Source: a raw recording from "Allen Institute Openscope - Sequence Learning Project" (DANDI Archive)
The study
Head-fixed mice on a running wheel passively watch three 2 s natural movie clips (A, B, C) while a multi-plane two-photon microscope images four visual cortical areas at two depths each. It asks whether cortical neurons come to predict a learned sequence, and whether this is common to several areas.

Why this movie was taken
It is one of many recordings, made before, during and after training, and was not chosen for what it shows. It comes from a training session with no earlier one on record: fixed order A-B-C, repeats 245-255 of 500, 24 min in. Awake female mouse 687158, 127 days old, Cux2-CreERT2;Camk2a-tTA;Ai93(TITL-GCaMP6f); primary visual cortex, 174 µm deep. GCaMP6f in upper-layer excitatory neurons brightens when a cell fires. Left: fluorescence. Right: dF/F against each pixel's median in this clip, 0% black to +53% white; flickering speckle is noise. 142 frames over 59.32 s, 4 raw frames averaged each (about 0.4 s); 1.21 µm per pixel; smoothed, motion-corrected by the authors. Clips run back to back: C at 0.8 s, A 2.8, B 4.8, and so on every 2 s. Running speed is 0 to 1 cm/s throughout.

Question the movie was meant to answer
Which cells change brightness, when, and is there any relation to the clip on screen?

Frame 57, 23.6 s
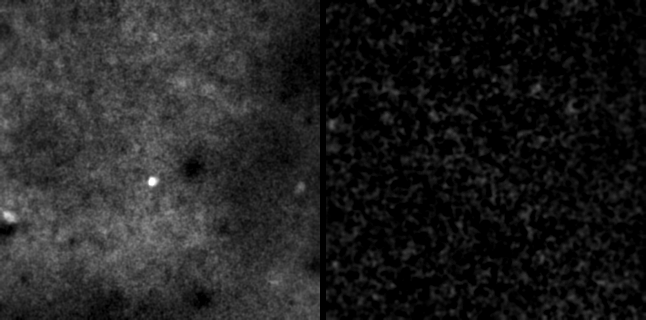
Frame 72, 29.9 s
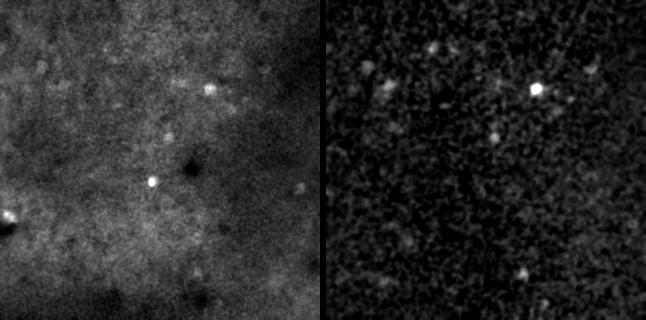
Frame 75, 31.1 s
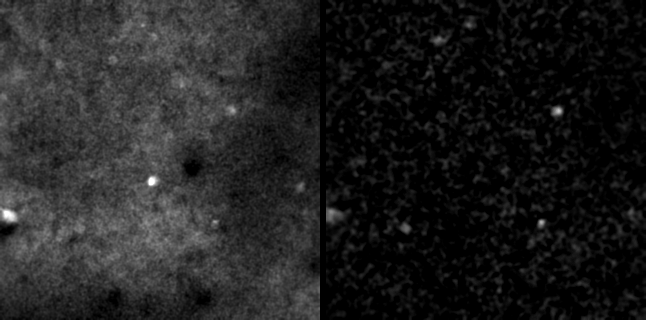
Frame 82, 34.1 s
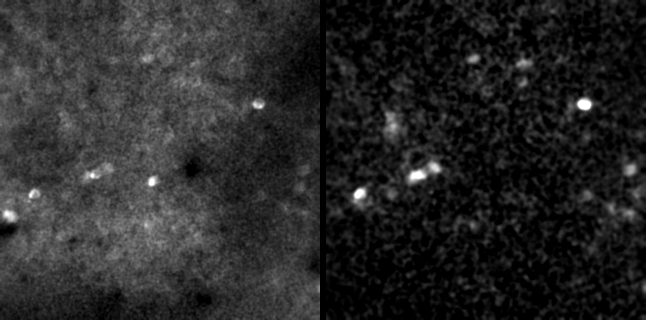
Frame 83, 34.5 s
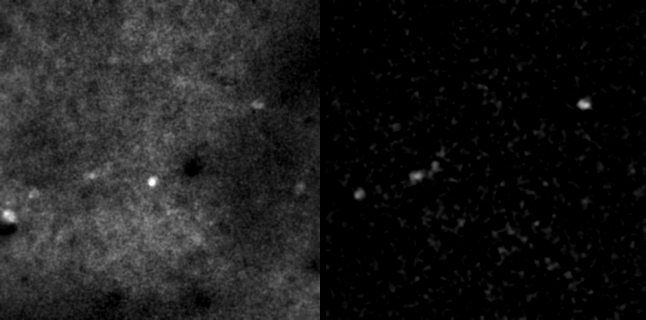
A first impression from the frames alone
B and C responses may alternate on every other A-B-C cycle (about 12 s). Seen: from the B at 22.8 s the upper B soma goes weak, strong (29.9 s), at most weak, strong (42.1 s), silent, strong (53.9 s) over six successive Bs. The upper-left C soma goes strongest (20.2 s), absent, present (32.0 s), not clear, strong (43.8 s), absent. The lower-right C soma is strong in the same two Cs (32.0 and 43.8 s), so it appears to be recruited with it. The C at 54.8 s breaks the pattern, and earlier passes do not alternate. Inference: the stimulus is identical each cycle, so alternation would need a memory longer than 6 s (slow adaptation and recovery, or short-lived suppression after a strong response) or an infraslow arousal, gaze or vasomotor rhythm near twice the cycle length. Averaging over repeats would hide it. The pattern was noticed afterwards in few passes, so chance is a serious alternative.

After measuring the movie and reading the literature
Every-other-cycle responses: probably chance, not memory
Three visual-cortex cells did respond more on every other showing of a repeated film sequence for about half a minute, but only 2 of 20 clip-driven cells alternated on their own statistics and the clearest cell fired at seven showings in a row the next day, so ordinary response variability is likelier than memory, although a brief shared rhythm is not excluded.

Three somata in upper-layer V1 each respond at a fixed time in one film clip and stay nearly flat in the other two. All three named cells show the values the first reader described. From 22.8 s the upper B cell gives 17, 63, 13.5, 59, 3 and 69% on successive Bs. The upper-left C cell gives 109, 9, 44, 10, 87, 1, then 4, and the lower-right C cell peaks in the same two Cs (83, 42). Movement is at most 0.2 px. Display clipping affects the brightest C frames but would flatten peaks rather than create alternation. The excerpt is the main hazard: about 10 of 500 repeats.

What could not be tested comes first: the remaining repeats, pupil and gaze. One result also goes against my reading. All 7 of 7 clip-locked B and C cells lean to the same alternate cycles, with p = 0.013-0.016 when cells of a clip are shuffled together. Nine such tests in this movie bring it to about 0.12, and the four cells not named give p = 0.12. The A cells do not join in consistently (5 or 8 of 13, depending on grouping).

A cell-level memory of the previous cycle is poorly supported. Only 2 of 20 clip-locked cells alternate individually, and their mean alternation equals chance (p = 0.57); adjacent responses are more alike than shuffled ones. The test finds the visible B cell and would usually find +/-40% alternation across all cells, but not +/-20% or a small subset. The B cell's p of 0.012 becomes 0.107 over 20 cells and 0.315 allowing for choice of run. Strong responses are not followed by weaker ones here (43 events, p = 0.82), and the upper-left C cell first grew over four consecutive passes. One other mouse shows nominal reduction (p = 0.024, 1 of 4 movies).

Next day the same B cell fires strongly at seven Bs in a row after missing two. It fired on 8 of 8 running and 0 of 2 stationary passes, which hints at behavioural state but is post hoc and confounded with time. None of five other movies gives a repeat supported by all tests, though mouse 703102 is nominal on one (p = 0.021) and two random-order movies hold too few cells.

Precisely timed movie episodes with varying gain are established in mouse V1 (PMC8397750). The record reports no alternation, and I found no paper from it. I conclude: variable responses with a probable chance run, about 75%; the cause is untested, and a short shared rhythm near 12 s stays open at about 10-15%.

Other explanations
1. Transient infraslow arousal, gaze or vasomotor rhythm near 12 s (about 15%). For: 7 of 7 B/C cells share parity; 12 s power is 4.0 times median for vessel 1 and 2.8 for global brightness, which one spectral bin can reach by chance (inference). Against: only 5 of 13 A cells share that parity when A follows C, 8 of 13 have it when A precedes B; A-cell mean p = 0.78; cycle-parity p = 0.15 and 0.55 for two crude vessel areas, 0.78 global brightness, 0.83 and 0.87 shifts. Pupil and gaze unavailable.
2. Adaptation or suppression lasting over 6 s after a strong response (about 5%). For: B cell run; mouse 684475 has nominal post-strong reduction, p = 0.024, 1 of 4 movies. Against: upper-left C cell rises 23-64-91-109 on consecutive passes; no reduction in this movie, p = 0.82; seven consecutive strong B responses next day.
3. Cell-specific two-cycle counting (about 3%). For: B cell alone, uncorrected. Against: no repeat next day.
4. Artefact of motion, frame averaging or display (about 2%). Averaging four raw frames preserves transient area, and a 6 s cycle is 14.26 frames, which would beat near 4 cycles, not 2 (arithmetic). Window means show the same runs. Clipping compresses tall peaks so works against contrast. Excerpting matters most: about 10 of 500 repeats, so a chance run is easily seen.

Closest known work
Nearest opened: PMC8397750 (Xia et al. 2021, passages): mouse V1 two-photon, repeated natural movie; sparse precisely timed episodes with stochastic spiking and varying gain. Same: preparation and intermittent, precise episodes. Differs: emphasis on weeks; no every-other-repeat pattern in passages read. Left as new: only an uncorrected, possibly chance 12 s parity in one minute.
PMC9020820 (opened passages): mouse dLGN movie responses, higher rates and lower reliability during running. Differs: thalamus, no alternation.
PMC6458908 (opened passages): infraslow firing linked to pupil, cells of both signs. Differs: mouse frontal cortex, no repeated movie.
PMC4534383 (opened, no passage matched; abstract): shared gain and offset in visual cortex.
PMC8967903 (not opened; abstract): running and Allen visual areas.
PMC3563653 (not opened): cardiac calcium alternans, formal resemblance only.
Searches for alternation in cortex found no match.

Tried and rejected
Peak against window mean: same runs. Motion, brightness and two vessel areas as drivers: no significant cycle parity (redoing part of a check, which crashed). Population parity by clip, 12 tests: one nominal, day-128 C p = 0.042. Mean lag 1 is slightly more negative than shuffled in all three other training movies (-0.256, -0.246, -0.241 against about -0.205; p = 0.19-0.28), the alternation direction but not significant. Joint parity across clip pairs and three groupings in four movies, 36 pair tests: only main B-C is nominal with common shuffling; CA in 684475 has p 0.046-0.048 with independent shuffling but 0.24-0.25 with common. All main cells, one grouping: p = 0.030, others 0.17 and 0.79. Post-strong reduction: nominal in 1 of 4 movies. Day 133 random order: B cell 11, 5, 0, 67; upper-left C cell 1, 50, 16, 1, 65, 40, 4, 1, 8, 47, intermittent. Lower-right C cell was weak on day 128 (at most 11%), uninformative. Day-128 running: 18 of 22 cells larger, 4 smaller, confounded with time.

